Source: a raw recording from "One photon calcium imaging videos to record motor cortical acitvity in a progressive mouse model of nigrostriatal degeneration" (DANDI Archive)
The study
MitoPark mice gradually lose nigrostriatal dopamine neurons, modelling progressive parkinsonism. MitoPark and control mice were recorded at several ages during a reach-to-grasp task, to study motor cortical activity and skilled movement as striatal dopamine declines.

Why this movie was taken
It is one of many longitudinal recordings, not chosen for what it shows. MitoPark mouse ncb1940, 20-week age point, moves freely; reach times are not given. Primary motor cortex (M1), listed as layer 5 corticospinal neurons, is seen from the side through a prism lens with a head-mounted one-photon microscope. Viral CaMKII-GCaMP6f, targeting excitatory neurons, brightens as calcium rises. Left: fluorescence with out-of-focus glow; any vessels look dark. Right: local dF/F, -0.4% (black) to +5.3% (white), minus a 25 px blur that removes field-wide changes, and zeroed at each pixel's 25th percentile; active neurons appear as bright spots, but vessel edges can show with motion or width changes. Recorded at 20 Hz, 7 raw frames averaged per movie frame (about 0.35 s), so brief events are smoothed; 171 frames, 0 to 59.45 s, excerpted from a longer session. No motion or bleaching correction applied here. Scale not recorded; the view may be rotated or mirrored.

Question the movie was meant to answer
Which neurons in this M1 field change calcium signal, when, and how are these changes distributed in space and time?

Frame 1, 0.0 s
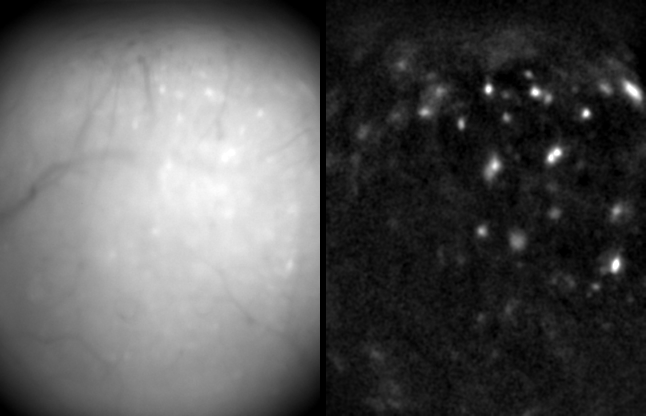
These are excitatory neurons of primary motor cortex, listed as layer 5 corticospinal cells whose axons carry motor commands to the spinal cord, although the CaMKII promoter alone does not single out that class. When such a neuron spikes, voltage-gated channels admit calcium, which GCaMP6f reports as a brightening that outlasts the spikes by some hundreds of milliseconds. Basal ganglia output reaches M1 through the thalamus, so losing nigrostriatal dopamine could change which cells fire, how often and how synchronously. In other MitoPark work, dopamine loss is well advanced by 20 weeks; this movie samples the cortical activity that remains, without reach times to tie it to movement.

The population is already sparsely active: roughly 15 to 20 compact, soma-sized spots stand above their own low-activity levels, including two touching spots that are probably neighbouring cells active together. They concentrate in one sector of the field, while the rest is nearly silent, perhaps because expression or focus is poorer there. Softer spots are probably out-of-focus neurons, and the elongated one at the field's edge could partly reflect motion or lens distortion. One frame cannot show whether these calcium signals are rising or decaying.

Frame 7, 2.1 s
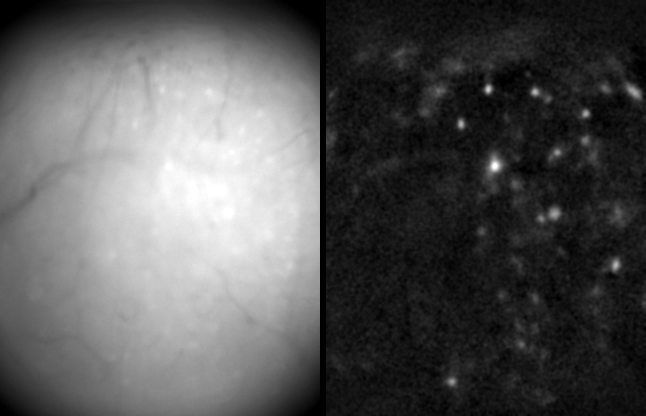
The active ensemble is winding down while a few other neurons are recruited, so the population is changing membership as well as quieting. Most cells bright at the start lose calcium signal gradually over about two seconds, including the touching pair and the large soft spot, which nearly vanishes. A single-spike GCaMP6f transient usually decays faster, so these cells probably carried a large calcium load from a burst, or kept firing at a falling rate. Their shared decline suggests a common drive has weakened, though its onset was not recorded.

Meanwhile the undivided fluorescence swells by about 3% across the centre and flank, even between the distinct somata, building from 1.0 s to a peak at 1.8–2.1 s. Tissue shifts are too small to produce this, so out-of-focus neurons or neuropil there are probably recruited as the sharp cells decline; a focus or blood-flow change is not excluded.

Other cells keep different timing: one brightens by 0.3 s and holds until about 1 s before fading, another climbs until about 1.4 s and remains active, and one bright cell persists as its neighbour dims. A compact cell lights up at 1.7–2.1 s in the formerly quiet sector, so at least some neurons there are labelled and able to respond.

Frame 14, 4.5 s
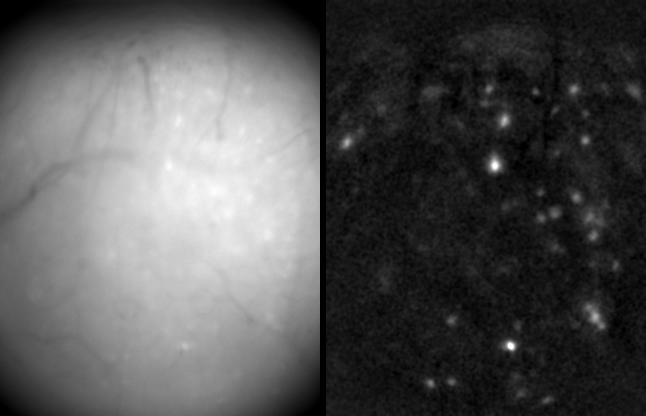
Activity is passing from one set of neurons to another, and the new cells join one after another rather than in a single synchronous burst. Most earlier participants keep losing calcium signal, and the broad centre-and-flank glow of 1.8–2.1 s drops by about two thirds by 2.8 s. One cell near the dark vessels brightens by 2.4 s and is fading by 4.2 s. Two others start around 2.8 s, peak near 3.5–3.8 s and then decline; another climbs only from 3.8 s. At 4.5 s still more are just appearing, including one at the far flank. These staggered onsets suggest that inputs, or thresholds, differ between cells; without reach times, a movement-related sequence and spontaneous activity look alike.

The formerly quiet sector, far from the first ensemble, now holds several active cells: one intensifies between 2.8 and 3.5 s and stays bright, two peak near 2.8 s and wane, and a tight group lights up nearby. Its earlier silence was therefore largely inactivity, not missing label. The brightest central neuron has stayed high for all 4.5 s, so it is probably still firing.

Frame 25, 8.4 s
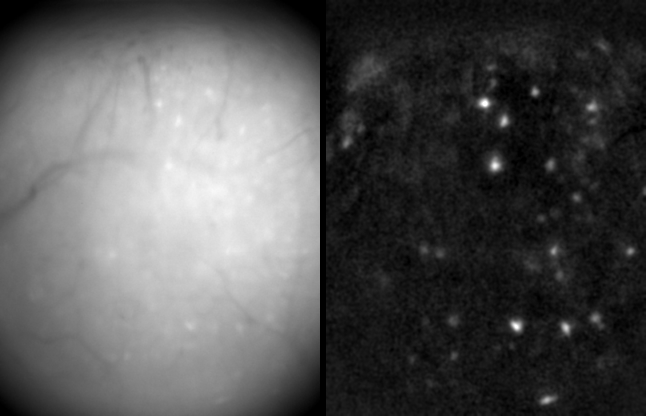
Activity keeps turning over one cell at a time: individual neurons switch on and off on their own schedules, with no population-wide burst. In the sector far from the first ensemble, the bright neuron of 4.5 s fades by 5.9 s while a close neighbour rises from about 5.2 s and stays bright to 8.4 s. The tight group nearby dims, then one cell there brightens again at 6.3–7.0 s, suggesting a second bout of spiking. A flank neuron peaks around 6.3–7.0 s and then decays, whereas a cell near the vessels and another in the far sector become bright only by 8.4 s. Neighbours therefore probably differ in synaptic drive or excitability.

The central neuron climbs in the undivided fluorescence until about 6.0–6.6 s and has lost about a fifth of that rise by 8.4 s. This far outlasts GCaMP6f's own decay; sustained firing remains likely, though abnormal calcium handling is possible. The neuron that began climbing at 3.8 s, between it and the vessels, becomes nearly as bright by 5.9–6.6 s and then weakens sooner. A broad, soft signal that appears by 5.2 s and then fades is probably an out-of-focus cell or neuropil.

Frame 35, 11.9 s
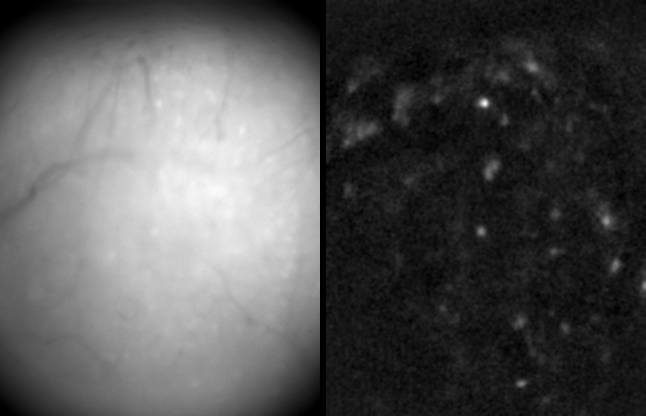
The active population thins out, mainly because cells in the far sector fall quiet and few replace them. Its brightest neurons at 8.4 s lose most of their calcium signal by 10.1 s, as firing probably slows or stops. One cell further out brightens by 10.8 s, stays bright to 11.2 s and is weaker at 11.9 s.

The central neuron finally declines, so its long plateau was not permanent calcium overload. A close neighbour brightens around 9.4 s, then fades. Below this pair, another cell climbs from 9.1 to about 10.1 s and decays over the next two seconds; its slow rise suggests accumulating spikes rather than a single one. The neuron at the vessel tip instead stays bright throughout, probably through repeated firing.

By 11.9 s, several flank cells have newly brightened, so recruitment continues. Broad, soft patches near the large vessel could be out-of-focus cells or neuropil, but tissue motion may contribute.

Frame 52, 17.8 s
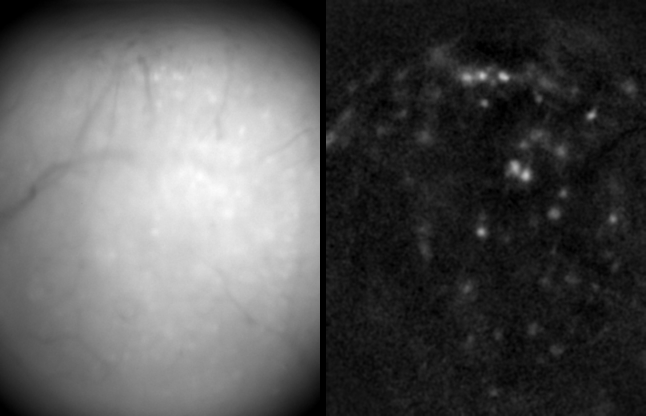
Activity concentrates in a small cluster beside the vessel tip, where neighbouring neurons are recruited over several seconds and stay active in overlapping bouts. Several cells there first rise by 12.9 s, and different members dominate until three bright somata form a row at 17.8 s. Their loose overlap suggests shared input with cell-specific timing, rather than one synchronous burst. The vessel-tip neuron fades by 14.0 s, brightens again at 14.7 s and then declines, so its firing now comes in bouts.

Elsewhere, turnover continues: flank neurons peak around 14.0 s and fade, far-sector cells reactivate at 14.0–16.8 s before most quieten, and another neuron, beside a fine vessel, peaks near 16.1 s. A touching central pair, inconspicuous at 16.8 s, is bright by 17.8 s, consistent with near-simultaneous recruitment. A dark line along a fine vessel at 17.8 s indicates slight tissue motion or vessel change, which may affect some brightness but cannot easily explain these separate, cell-sized time courses.

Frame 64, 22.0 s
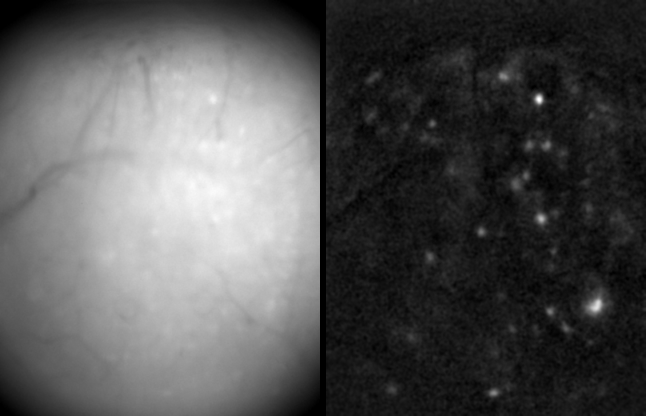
The active ensemble shifts again: the vessel-tip row and central pair wind down while separate neurons switch on elsewhere. Within the row, two cells dim first and the third holds through about 19.2 s before fading. The touching pair, bright together at 17.8 s, splits: one member weakens by 18.5 s while its partner stays bright to 20.6 s, then falls. Shared input may have recruited both, but their firing is not locked together.

A neighbouring arc of cells strengthens from 18.5 s, with different members leading until 19.9 s, before it too declines. This local overlap suggests common drive, although scattered light may blur boundaries. An isolated cell peaks near 18.5–19.2 s and decays over several seconds, probably with continued, slowing spiking.

Two far-sector neurons are bright at 19.9–20.6 s. By 22.0 s, a cell beside another vessel has risen sharply from a faint signal at 21.3 s, suggesting a burst. A larger far-sector patch brightens over the same interval; it may be overlapping cells or one with out-of-focus glow.

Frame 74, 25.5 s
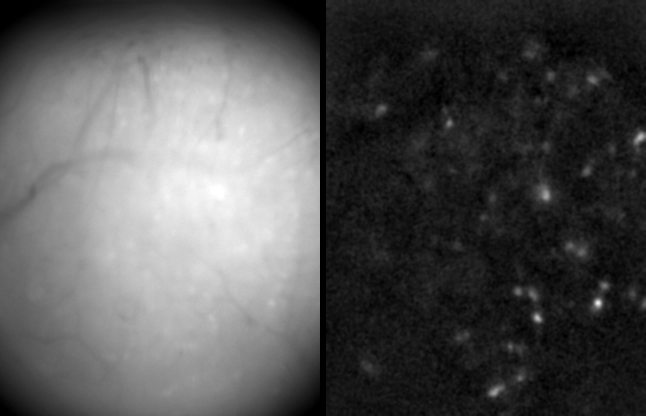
The ensemble turns over again, and recruitment shifts toward the far sector, where neighbouring neurons now join almost together. Three adjacent cells there, faint at 23.8 s, are clearly active by 24.5 s and remain so at 25.5 s, consistent with shared input, although 0.35 s averaging hides their exact order. The large patch beside them is widest around 22.7–23.1 s and shrinks to one compact soma by 23.8 s. One of two overlapping sources fades, while the surviving soma keeps climbing in the undivided fluorescence to about 24.2 s and loses nearly half its rise by 25.5 s, so their firing ends separately. Near the field's edge, another neuron dims at 22.7–23.1 s and brightens strongly by 24.5 s, suggesting a second bout of spiking.

The vessel-side neuron, high until 23.1 s, loses most of its signal by 24.5 s, as spiking probably stops. Between other vessels, one of two neighbours surges at 24.5 s and decays within about a second, consistent with a short burst; dark vessel edges then indicate motion, so its tail need not be a dendrite. A central source brightens only by 25.5 s.

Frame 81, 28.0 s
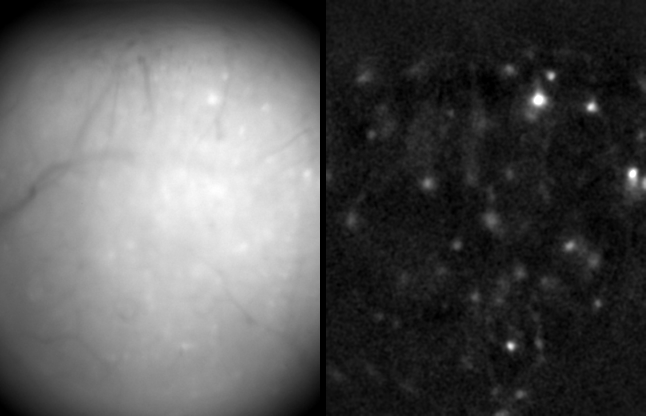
Recruitment swings away from the far sector to a few strongly active neurons at the opposite side and flank. The three far-sector neighbours that joined almost together fade by 27.3 s, but a nearby cell climbs from 25.9 to 26.6 s and stays bright, so local drive has become selective rather than vanished.

On the opposite side, one neuron rises at 25.9 s, peaks around 26.6–27.3 s and then weakens. Its neighbour beside a fine vessel is faint at 26.6 s, surges by 27.3 s and is still intense at 28.0 s. This neighbour sits exactly where the vessel-side neuron was active at 16.1 and 22.0 s, so one cell has probably fired in three bouts about six seconds apart. The surge also shows in the undivided fluorescence, so it is no product of background subtraction and probably reflects a prolonged burst. A third cell dims at 27.3 s and rebrightens by 28.0 s, suggesting two bouts. The edge neuron builds in steps from 25.9 s, consistent with accelerating firing, and a neighbour joins by 28.0 s.

The central source that brightened at 25.5 s fades within two seconds. Streaks along vessels at 28.0 s probably reflect motion or vessel changes, not dendrites.

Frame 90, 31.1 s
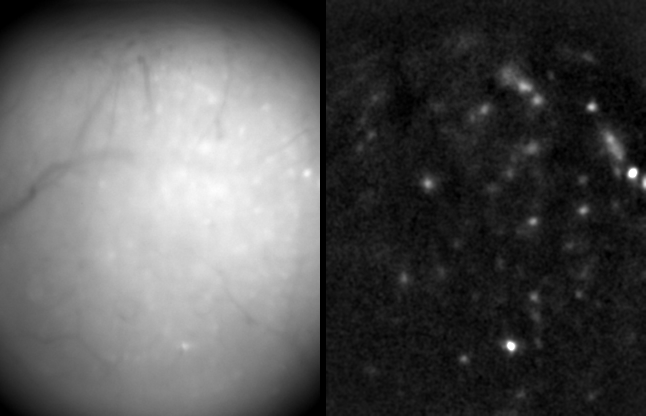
Activity is handed between close neighbours while a few neurons sustain their firing. The intense neuron beside the fine vessel stays high until 29.0 s, then loses most of its signal by 31.1 s, as its prolonged burst probably ends. An adjacent source appears around 29.0 s and is strong by 30.1 s as the first declines, so the two are timed separately, even if they share input. The edge neuron remains intense throughout, suggesting continued spiking.

In the far sector, the bright neuron dims from 28.7 to 30.1 s and then rebrightens sharply by 30.8 s, consistent with a second burst. Two neighbours do the opposite, peaking near 30.1 s and then fading, so local drive is not uniform; this alone does not show inhibition. Centrally, one cell is recruited by 29.4 s and another by 30.8 s.

An elongated signal next to the edge neuron strengthens from 28.7 s. It could be an out-of-focus cell stretched by the lens, or a process, so its shape cannot identify a dendrite.

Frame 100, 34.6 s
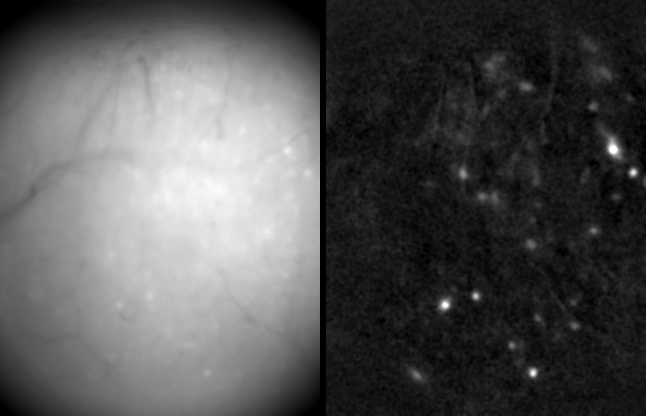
The far sector hands activity between neighbours again, this time over about two seconds. Its bright neuron stays intense until 32.2 s, then decays to a faint spot by 34.6 s, so its second burst probably ends. As it declines, a cell further off, faint at 31.8 s, climbs to a peak around 33.6 s. Two more, weak at 33.9 s, are bright by 34.6 s, suggesting fresh bursts.

Centrally, about four adjacent neurons are active together at 31.8 s and mostly fade by 33.6 s. That brief co-activation suggests shared input, though it stays local.

At the flank, the edge neuron weakens after 32.9 s, as its long firing probably slows. The elongated signal beside it shrinks while a compact, soma-sized core intensifies from 33.6 s, also visible in the undivided fluorescence. It therefore probably includes a cell body with a separate or out-of-focus source. Vessel streaks show motion at 34.6 s, but the core predates the strongest streaks.

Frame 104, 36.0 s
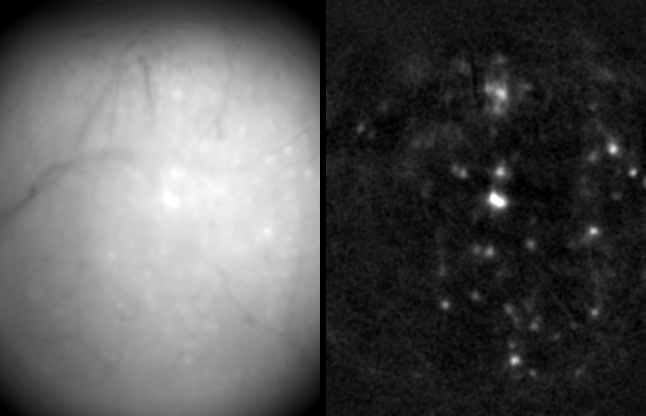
Activity shifts to the centre of the field, where neighbouring neurons are recruited together over about a second. A faint central source at 34.6 s strengthens by 35.0 s and resolves into two touching parts by 35.3 s. These surge to the strongest signal in the field by 36.0 s, probably two adjacent cells bursting on shared input. The surge is clear in the undivided fluorescence and grows as vessel streaks weaken, so motion cannot explain it. The dark surround may come from background subtraction and is not evidence of inhibition. A nearby soma joins by 35.3 s, and a broader cluster beside the vessel tip builds until 36.0 s, probably overlapping cells with some neuropil or out-of-focus glow.

Elsewhere, the far-sector neurons bright at 34.6 s decay within about 1.5 s, consistent with brief bursts, while a neighbour brightens from 35.3 s. The compact flank core dims after 35.3 s as another flank cell strengthens, so recruitment remains selective rather than population-wide.

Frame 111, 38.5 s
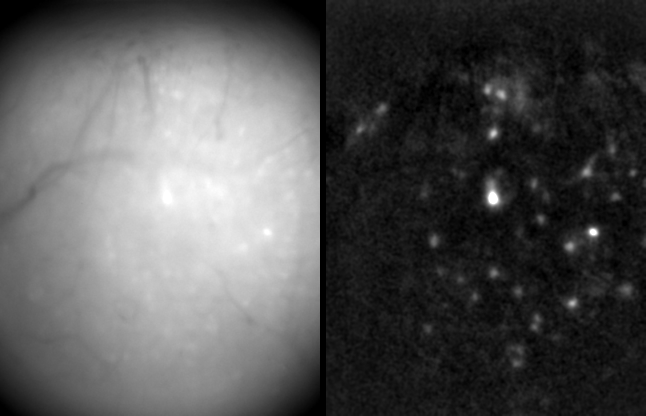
The central burst narrows to one sustained neuron, and around it recruitment broadens abruptly at the end. The lower part of the touching pair loses most of its signal by 37.1 s, while its partner stays at the field's strongest level through 38.5 s, also in the undivided fluorescence. Shared input may have recruited both, but their spiking ends separately. A fainter extension then runs from the survivor; it could be a process or another overlapping cell.

A flank neuron intensifies by 37.1–37.8 s and stays high, while its neighbour remains weak until 37.8 s and then doubles by 38.5 s, so the two do not fire in step. The vessel-tip cluster fades to two distinct somata, and a separate cell beside it switches on between 37.1 and 37.8 s and persists. Another, below the central neuron, appears over the same interval but weakens by 38.5 s, consistent with a brief burst. Most far-sector cells bright at 36.0 s wane, but different cells replace them. Between 37.8 and 38.5 s, active sources rise from about 20 to 30 across far sector, centre and flank, suggesting a brief common rise in drive.

Streaks at 37.8 s indicate vessel motion, so the branched signal beside a fine vessel at 38.5 s is not secure evidence of a dendrite.

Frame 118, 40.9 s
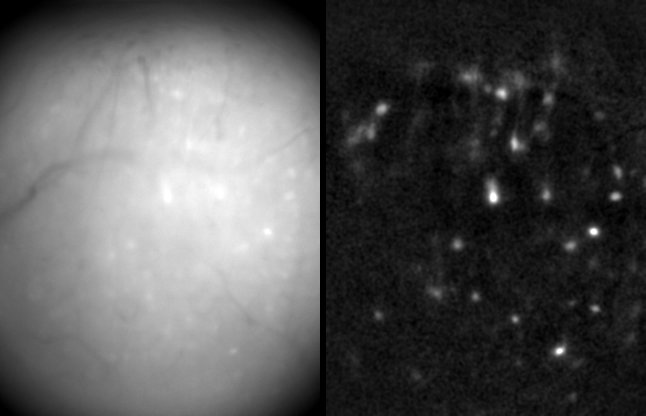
Two neurons keep firing while the population around them turns over. The central neuron and the bright flank neuron stay high throughout, probably through continued spiking. The central neuron's extension rounds into its own soft blob at 38.8–39.9 s, before stretching again, which favours a second overlapping cell over a process.

Another flank cell, faint at 38.5 s, is strong by 39.2 s, holds to 39.9 s and loses over a third of its signal by 40.9 s. A neighbour joins by 39.9 s, so local recruitment is staggered. The soma just below the vessel-tip cluster and the branched source both fade by 39.9 s. Between them, a cell appears at 39.9 s and brightens by 40.2–40.6 s; its thin tail lies among vessel streaks, so it need not be a dendrite.

In the far sector, the group active at 38.5 s fades while drive passes between single cells: one neuron peaks at 39.5–39.9 s and weakens, and another climbs from weak at 39.9 s to intense by 40.9 s. The latter also brightens in the undivided fluorescence, suggesting accumulating spikes in a burst. Across the field, about 30 sources are active at once, so turnover keeps the ensemble large rather than shrinking it.

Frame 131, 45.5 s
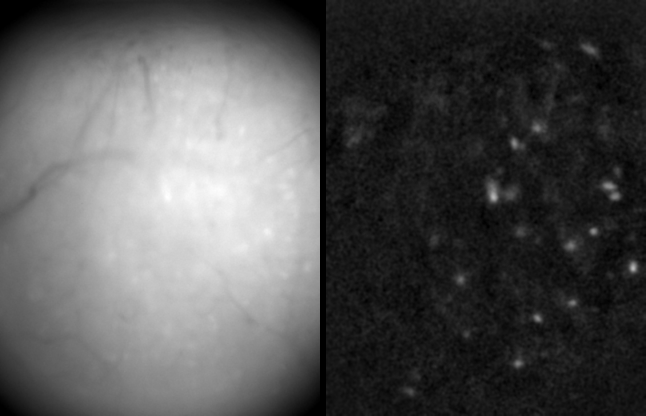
The ensemble quiets as its two long-active neurons lose calcium signal, while brief local recruitment continues around them. The bright flank neuron dims steadily from 41.6 s, as its spiking probably slows. The central neuron also weakens, but the blob above it fades by 43.4 s and returns at 44.8 s while the lower soma stays lit, further supporting a separate cell. A softer neighbour beside it joins by 43.4 s and wanes by 45.5 s.

At the flank, one cell peaks at 41.6–42.3 s and declines; a touching neighbour switches on only by 44.8 s. Another, nearer the edge, climbs from 41.6 s to a peak around 44.1 s, suggesting accumulating spikes. Two adjacent cells below the vessels peak in turn, at about 42.3 and 43.4 s.

The intense far-sector neuron fades within 1.5 s, as its burst probably ends, and several weaker cells there appear by 44.8–45.5 s. Continued onsets argue against focus loss alone, though it may contribute to the final dimming.

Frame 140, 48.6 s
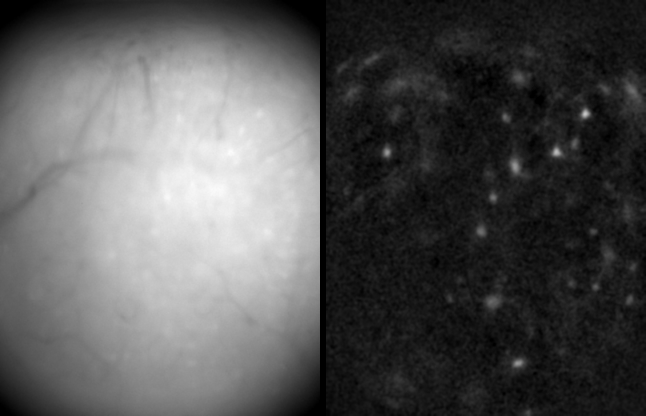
The ensemble thins to its quietest around 46.9–47.6 s, then refills with different neurons, several joining within about 0.7 s at the end. The flank pair fades by 47.6 s, while the central neuron's upper blob disappears and its lower soma persists weakly. This split again favours two cells. The soma just below becomes distinct at 46.9 s, peaks around 47.6 s and then declines.

Near the vessels toward the flank, one neuron rises at 46.2–46.5 s, peaks again at 47.9 s and fades by 48.6 s as an adjacent cell surges. Another cell further up is clear by 48.3 s and intensifies; both surges appear in the undivided fluorescence. These two occupy the positions of cells bright in the opening second, one of them a member of the touching pair, and neither has fired strongly since. A neuron above the centre, faint at 47.6–48.3 s, strengthens by 48.6 s.

In the far sector, one cell peaks briefly around 46.5–46.9 s, while another nearly falls silent before brightening sharply at 48.3 s, suggesting a second bout. These close onsets across separate regions suggest a shared rise in drive. Undivided fluorescence also swells diffusely beside the large vessel around 47.6 s, so the spot there is less secure as a cell; neuropil or vessel change could contribute.

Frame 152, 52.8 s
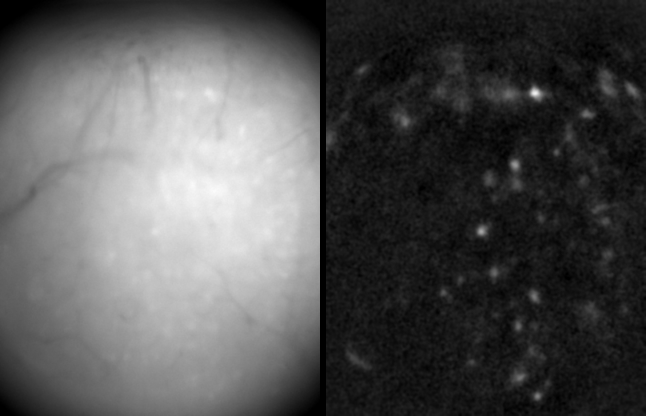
Part of the opening ensemble fires again. About nine of the 21 sources clearly active in the first second return to a comparable threshold between 49 and 52 s, including the elongated edge source, one member of the touching pair and several cells among the vessels; at most other times only one or two are active. The match to the opening pattern peaks near 50.4 s and is better than random shifts of the same time courses give. Shared input, recurrent connections or a repeated movement could reassemble these cells.

Their timing is staggered. Two cells near the vessels and flank peak around 49.3–50.0 s, one fading sooner. A cell nearer the middle is weak until 49.3 s, surges by 50.0 s, peaks around 50.7 s, also in the undivided fluorescence, and then weakens. The neuron above the centre surges by 49.3 s, stays intense to about 51 s and decays; it was not in the opening set but matches one of the central pair of 17.8 s. A weak touching source becomes distinct below it at 52.1 s.

The far sector does not share this: its newly bright cell wanes by 49.3 s, the sector is nearly silent at 50.0–50.7 s, and it refills from 51.4 s. Beside a fine vessel, a soft source at 50.7 s becomes compact and bright by 52.8 s, probably a burst. The adjoining diffuse band could be out-of-focus cells, neuropil or motion.

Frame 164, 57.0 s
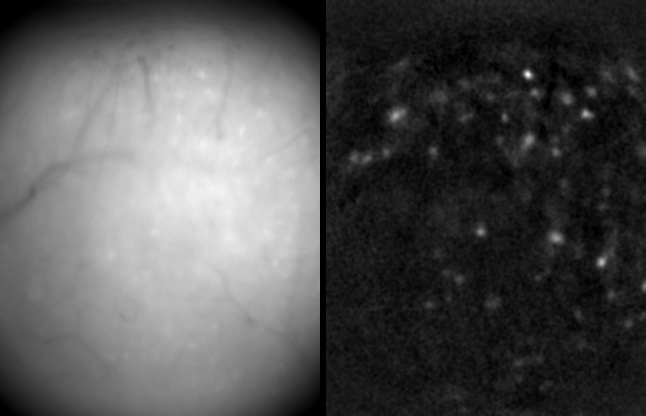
Activity moves from the far sector back to the cells among the vessels and the nearby flank. The far-sector group peaks at 53.5 s as a tight cluster and is nearly silent by 54.9 s. A few cells there reactivate at 55.6–56.3 s but are faint again by 57.0 s, so renewed drive is brief.

Beside the fine vessel, the bright neuron of 52.8 s weakens but persists, while a separate soma just above it switches on by 56.3 s and becomes the field's strongest by 57.0 s, also in the undivided fluorescence. A nearby cell, active at 52.8 s and lost by 54.9 s, returns in the same place at 56.3 s, suggesting a second bout. Two flank neurons flare at 53.5 s and decay; different ones rise at 56.3–57.0 s.

The neuron near the middle dips at 53.5 s, rebrightens until 54.9 s, then wanes, probably from renewed, slowing spiking. The earlier diffuse band partly resolves into soma-sized spots, favouring overlapping cells. Motion makes the row along the large vessel less secure.

